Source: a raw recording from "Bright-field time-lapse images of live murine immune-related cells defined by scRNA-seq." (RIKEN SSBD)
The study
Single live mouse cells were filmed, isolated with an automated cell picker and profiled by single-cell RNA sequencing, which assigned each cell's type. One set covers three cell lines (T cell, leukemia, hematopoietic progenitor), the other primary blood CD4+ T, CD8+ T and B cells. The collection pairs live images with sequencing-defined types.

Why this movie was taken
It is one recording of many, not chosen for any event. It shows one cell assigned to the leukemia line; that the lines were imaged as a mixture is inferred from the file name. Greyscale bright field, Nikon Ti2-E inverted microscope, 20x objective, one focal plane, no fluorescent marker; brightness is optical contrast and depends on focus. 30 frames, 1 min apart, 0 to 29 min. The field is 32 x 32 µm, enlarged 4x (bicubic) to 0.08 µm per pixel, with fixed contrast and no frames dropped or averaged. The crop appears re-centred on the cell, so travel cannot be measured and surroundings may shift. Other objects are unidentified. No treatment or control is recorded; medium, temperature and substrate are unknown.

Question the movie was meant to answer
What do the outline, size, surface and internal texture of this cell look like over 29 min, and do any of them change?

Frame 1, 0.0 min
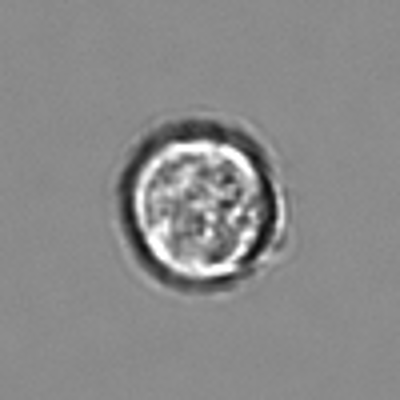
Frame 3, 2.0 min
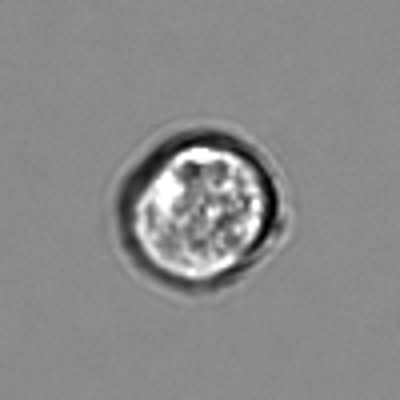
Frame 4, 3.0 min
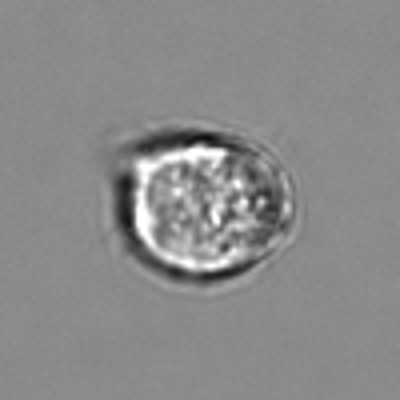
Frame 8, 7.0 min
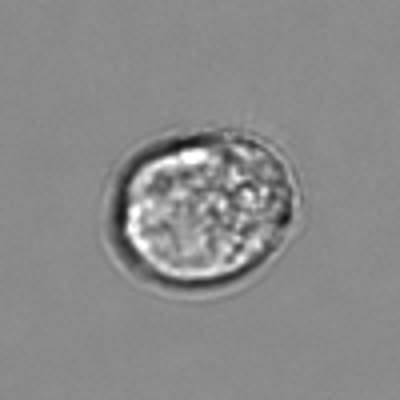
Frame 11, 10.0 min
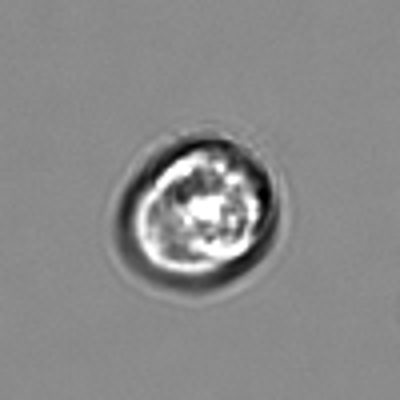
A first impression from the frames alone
A stationary lobe acts as a pivot that the body repeatedly slides over and off, rather than as a leading edge. In the frames, the lobe shows at 3-9 min, is hidden as the cell becomes compact at 10-12 min, and returns on the same flank at 13-17 min. According to the earlier background-referenced notes, the lobe margin stays within about 1-2 µm over this time while the opposite side moves several micrometres. Between 17 and 20 min the lobe goes from lying beside the body to lying at a steep angle to it, although its own place hardly changes. The inference is a polarised amoeboid cell whose thin end is anchored and whose tall body rocks around it, so shape cycles give almost no travel. Apparent lobe growth and retraction would then be largely exposure and covering. Local actin growth or blebbing could still contribute.

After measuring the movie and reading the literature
One cell edge stays stiller beside its lobe
In one of five filmed cells, a mouse leukemia cell, the outer edge beside a thin grainy lobe moved less than the rest of the outline for about 20 minutes, but whether the lobe was attached to the dish or acted as a pivot was not tested and some measurements speak against a fixed pivot.

This is one cell of five, and the main claim, that a stationary lobe is a pivot, cannot be tested fully. Attachment needs contact imaging, and separating exposure from growth needs frames every few seconds. Two tests that could be run went partly against it. With the narrow parts removed from the outline, the edge opposite the lobe moved more than the lobe edge in only 9 of 20 steps, though this also trims the lobe. And lobe texture was not fixed: it shifted 0.2-1.7 µm per min in the pairs that matched, including a joint 2 µm shift with the body between 19 and 20 min.

What is seen is more modest. After registration to the background, which closed exactly over all long loops, the raw outline is stillest on the lobe side. From 3 to 9 min it stays within 0.6-0.7 µm while the opposite edge ranges 1.8-1.9 µm. Over frames 1-21 the minimum is at 15 deg at all three raw thresholds, sd 0.45, against 1.7-2.0 opposite. The lobe points to 32-55 deg in the frames where it could be measured, so the match is only rough. Much of the contrast comes from a tail-like extension at frames 18-21: before it, the figures are 0.42 and at most 1.16 µm. Ratios of this size also arise elsewhere when the best direction is chosen.

In four compact frames (12, 15-17) a thin rim lies outside the dark edge of the body, so part of the lobe was covered and not withdrawn. In frame 13 no lobe is visible. The body centre changes bearing about a hand-placed lobe point by 83-150 deg between 5 and 23 min, with or without the tail. But the lobe was not tracked after frame 21, and simple travel of 6-7 µm past it would give the same change.

The image processing is unlikely to have made the still edge. Re-centring was undone, the movie has no averaging or projection, and jitter moves all sides alike. Late joint shifts could be stage jitter if the pattern belongs to the camera; the still particle argues against this without settling it. Bright field in one plane can also make thickness differences look like covering.

None of four other movies, three of the same line, shows a lasting lobe. The record has no paper and searches found none. The nearest paper opened is PMC9763939, on polarised leukemic B cells and failed uropod release under a drug. What remains here is a measured single case of a familiar behaviour: a polarised, weakly held cell with one stiller edge.

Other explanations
These overlap, so they do not sum to 100%.

1. Ordinary lamella or leading edge that stalls (about 25%). For: thin, grainy, outer edge still while lobe area grows. Against: later movement is past it, not led by it. Exposure and growth at the base look the same at 1 frame per min.

2. Plain translation and shape change of a weakly adherent cell, with no held pole (about 25%). For: whole-cell shifts of 1-2 µm, joint shift at 20-21, weak asymmetry before the tail. Against: 0.6-0.7 µm range at the lobe edge over frames 4-10.

3. Unreleased uropod (about 15%). For: a pole that stays behind. Against: no marker, and a separate tail-like extension.

4. Bleb cycles (about 10%). For: round outline and neck. Against: grainy and lasts for minutes.

5. Stage or registration error (under 5% for the still edge; perhaps 25% for later joint shifts). Jitter moves all sides alike and cannot still one. The pattern fits to about 0.03 µm and may belong to the camera; the particle suggests a still dish unless it is dust on the optics. The cell in plate12_79 moves 0.36 µm per min against 1.29 here, but on another plate.

6. Separate object under the body (about 5%). For: on-off covering. Against: continuous outline and texture in frames 8 and 22-24.

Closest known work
Nearest opened: PMC9763939 (passages read): live imaging of confined B-cell leukemia and lymphoma lines; polarised cells with uropods; ROCK inhibition gives elongated cells ascribed to failed uropod de-adhesion. Same: polarised leukemic cell and a pole that stays behind. Differs: human B lines, confinement, drug. Left as new: only a one-cell, background-registered measurement of a stiller lobe edge.

PMC7010256 (passages read): CLL cells with leading edge and uropod, time-lapse at 110 s. Same: spontaneous polarity. Differs: scores polarity and migration; no margin tracking in the passages read.

PMC3808352 (passages read): Filamin-A-null neutrophils fail to retract the uropod and adhere more. Same: a held pole. Differs: neutrophils, directed migration, stretched cells.

PMC5507894 (listing only): model of pseudopod plus body joined by a spring; collective motion.

PMC4328143 (listing only): stable-bleb cells, but fast and persistent.

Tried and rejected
Lobe detection from arcs lacking a dark rim was unreliable: it also picked the tail and small protrusions and missed thin slivers; used only for frames 6-8 and 18-20. Search for the stillest direction in sliding windows showed that such ratios arise by choice and in other movies. Lobe texture tracking gave usable matches for some pairs only (peak 0.45-0.62) and does not show fixed material. Removing narrow parts also trims the lobe, and at the third threshold raises the 15-deg sd to 0.90, so it is a harsh test; its result is nevertheless reported against the claim. My first version said that the minimum lay exactly on the lobe side; that was wrong.

